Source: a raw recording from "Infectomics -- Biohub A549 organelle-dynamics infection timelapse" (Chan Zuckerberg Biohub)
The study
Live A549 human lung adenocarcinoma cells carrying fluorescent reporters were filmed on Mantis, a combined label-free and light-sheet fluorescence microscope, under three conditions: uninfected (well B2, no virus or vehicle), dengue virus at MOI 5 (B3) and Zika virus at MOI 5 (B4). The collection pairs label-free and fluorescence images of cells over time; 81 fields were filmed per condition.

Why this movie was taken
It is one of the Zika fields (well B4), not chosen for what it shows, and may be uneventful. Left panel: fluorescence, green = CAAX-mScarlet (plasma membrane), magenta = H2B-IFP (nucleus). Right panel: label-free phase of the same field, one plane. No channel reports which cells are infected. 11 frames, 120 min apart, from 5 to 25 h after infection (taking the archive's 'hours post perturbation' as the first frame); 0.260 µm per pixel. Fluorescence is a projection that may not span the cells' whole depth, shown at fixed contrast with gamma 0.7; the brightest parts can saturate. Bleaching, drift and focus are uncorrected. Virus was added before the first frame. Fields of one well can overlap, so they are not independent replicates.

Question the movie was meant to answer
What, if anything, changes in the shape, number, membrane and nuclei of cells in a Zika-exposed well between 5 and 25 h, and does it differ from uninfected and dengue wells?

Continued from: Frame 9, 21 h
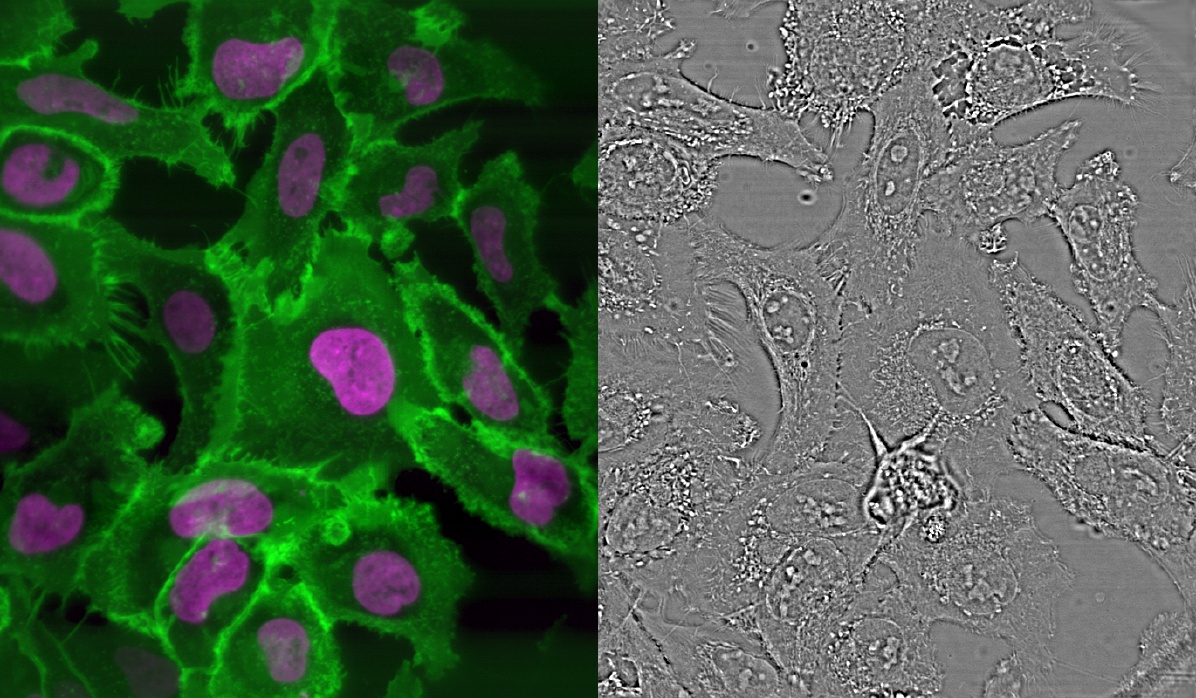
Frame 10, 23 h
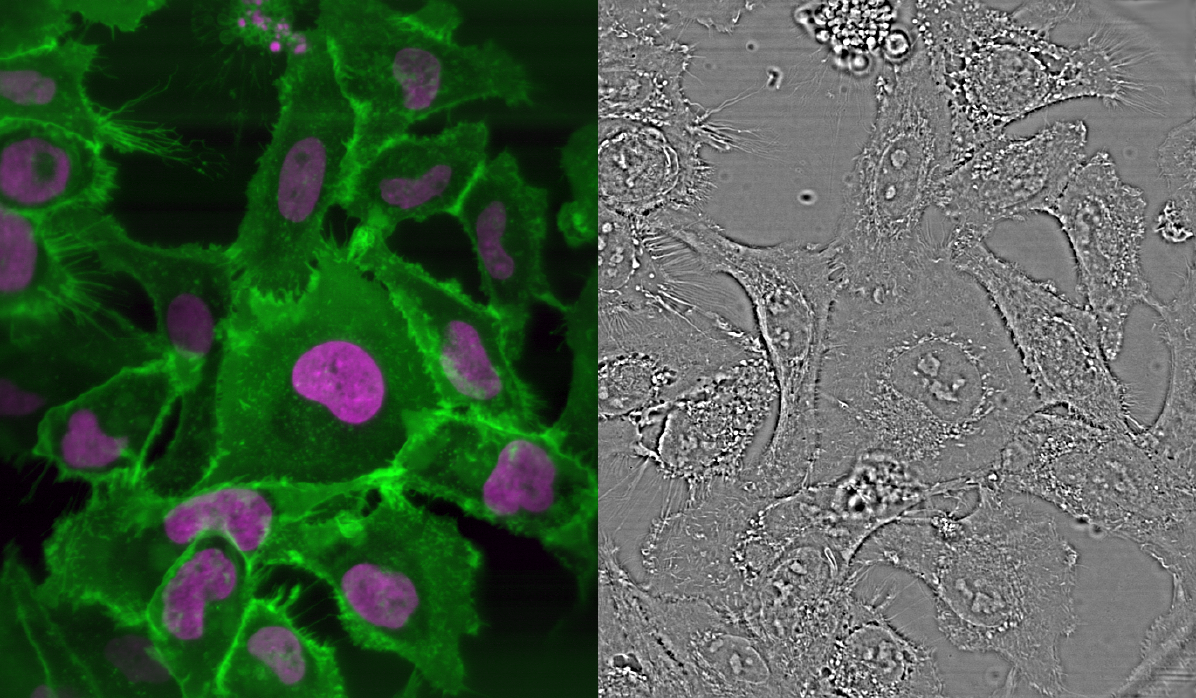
A second cell has died, this time with clear signs of apoptosis. The spread cell at the top, whose nucleus was intact at 21 h, is now a grape-like cluster of refractile bodies, several carrying small, condensed H2B pieces. Caspase-driven chromatin breakup and blebbing would produce this within two hours. In other work Zika raised caspase-3/7 activity only modestly in wild-type A549 cells, four days after a low dose (PMC7349056), so this unmarked death cannot be assigned to the virus.

The earlier collapsed cell remains without an H2B nucleus and is now flatter and less refractile among its neighbours, as a degrading corpse might be. The top-right cell's vacuole-like pockets are smaller and fewer without its dying, so that swelling looks reversible.

The C-shaped nucleus has closed into a ring around a CAAX-containing core, finishing the wrapping that began at about 17 h; a centrosome, Golgi or other compartment may occupy the hole. The notched nucleus in the lower cluster has instead bent into an arch over its neighbour's rounded border, so pressure from that cell now explains its dent better than an internal compartment alone. The upper-left cell has retracted, leaving long fibres, while the lower-left cell has contracted against the central one. Surviving cells remain motile.

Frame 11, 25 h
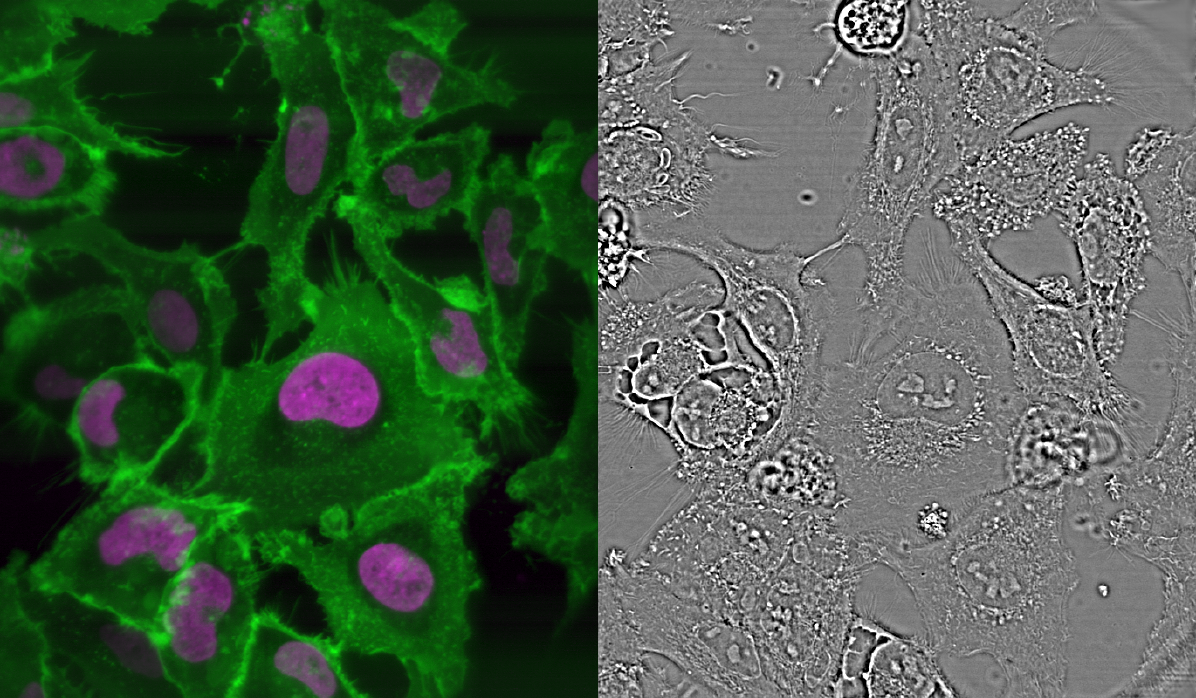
More cells are dying while the remaining cells keep spreading. The right-hand cell with the lobed nucleus, flat at 23 h, has collapsed into an out-of-focus refractile body with no matching H2B nucleus, and neighbours are advancing into its space. A left-edge cell, with an intact nucleus at 23 h, is now a refractile mass with only faint H2B pieces, which fits apoptosis. The first could still be a rounded cell above the fluorescence depth. The apoptotic cluster at the top is now a smooth-rimmed, granule-filled sphere with only faint H2B pieces, perhaps swelling in secondary necrosis.

The lower-left cell has rounded up, with a crescent nucleus pushed against its edge. Sharp lobed contours surround it and its dim neighbour in phase, and similar ones edge a cell in the lower cluster. These may be blebs, vacuoles or fluid-filled gaps; Zika causes vacuolation in other cell types (PMC7508361), but this is unproven here.

The ring-shaped nucleus persists around its CAAX-containing core. More upper-right nuclei are notched, and about half the nuclei wholly in view are now clearly concave, while the cell with the strongest H2B signal keeps its granule-facing dent. Late deaths and nuclear distortion fit viral injury, but this field alone cannot establish the cause.

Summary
These A549 cells live by cycles of adhesion, protrusion and retraction, with actin shaping their edges and cytoskeletal forces and organelles loading the nucleus. From 5 to 17 h they migrated, ruffled, dropped old contacts and spread into open substrate. By 11 h their contractile edges enclosed rounded gaps. Early nuclei were smooth ovals, but dents appeared from about 11–15 h, a few of them partly reversible. By 25 h about half the nuclei wholly in view were clearly concave, against none at 5 h, and one nucleus had closed into a ring.

At 19 h the bridging cell collapsed into a refractile body with no visible H2B nucleus, probably dying, and a neighbouring region showed a cell with vacuole-like pockets that later receded. A cell at upper right condensed its chromatin, and by 21 h two small, equally faint nuclei in its place suggested a completed division. At 23 h the upper cell fragmented its chromatin and blebbed, the clearest apoptosis. By 25 h two more cells had probably died and another had rounded up, while survivors kept spreading. Whether Zika drove this late change remains unknown.

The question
This movie answers the question partly. Shape remodels throughout, nuclei become more distorted (compare 5, 15, 21 and 25 h), and death appears only from 19 h, with clear apoptosis at 23 h and two further probable deaths at 25 h. Nuclei in view, counting those cut by the edge, rise from about 15 at 5 h to 19 at 21 h and stand at about 18 at 25 h, but migration and one probable division confound that count. The membrane reporter shows ruffles and mobile patches; its mean signal falls by about a quarter after 11 h, as it does over the movie in one uninfected field, so bleaching may suffice.

A small comparison helps. The share of the phase image occupied by highly refractile material stays near 1% here until 17 h, then rises to 5.5% at 19 h and 9.3% at 25 h. One dengue field rises similarly (1.6 to 10.3%) with blebbed corpses and a foam of vacuoles. Three uninfected fields never exceed 1.7%, show mitoses and no clear apoptosis. A second Zika field has two late apoptotic-looking cells but stays below 2%. Late death is therefore suggestive of infection, not specific to Zika, and uneven between fields. Nuclear dents are weaker evidence: uninfected fields carry them at all times, and the second Zika field shows no late rise. With so few fields, one well per condition and no infection marker, no cause is established.

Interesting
First, one left-hand nucleus wrapped itself around a CAAX-containing core: a notch about 1 µm deep at 15 h became 3 µm at 17 h, nearly 7 µm at 19 h and a closed ring by 23–25 h. The strongest-H2B nucleus has a much shallower dent, facing a CAAX-poor, granule-rich zone from 17 to 25 h. The deformation is certain, the cause is not: centrosome, Golgi, crowding or a viral compartment, which in other human cells is toroidal with the centrosome at its core (PMC13517270). Score nuclear concavity and rings blind across all conditions, then fix and stain for viral dsRNA or NS3, ER, Golgi and γ-tubulin.

Second, the central cell's CAAX patch lasted from 5 to 19 h, flattened the nucleus at 13 h, moved to its other side by 15 h, split by 17 h and was gone at 21 h. It is probably recycling-endosome or Golgi membrane, with moderate confidence. Test it with Rab11 and Golgi markers and microtubule depolymerisation.

Third, injury looks varied: two cells broke up their chromatin, others collapsed without a visible H2B nucleus, and one gained vacuole-like pockets at 19–21 h yet survived to 25 h. This could mean different pathways or merely nuclei above the imaged depth; confidence is low. Test it with deeper stacks, ER and endosome markers, a caspase-3 reporter, a membrane-integrity dye and caspase inhibition.

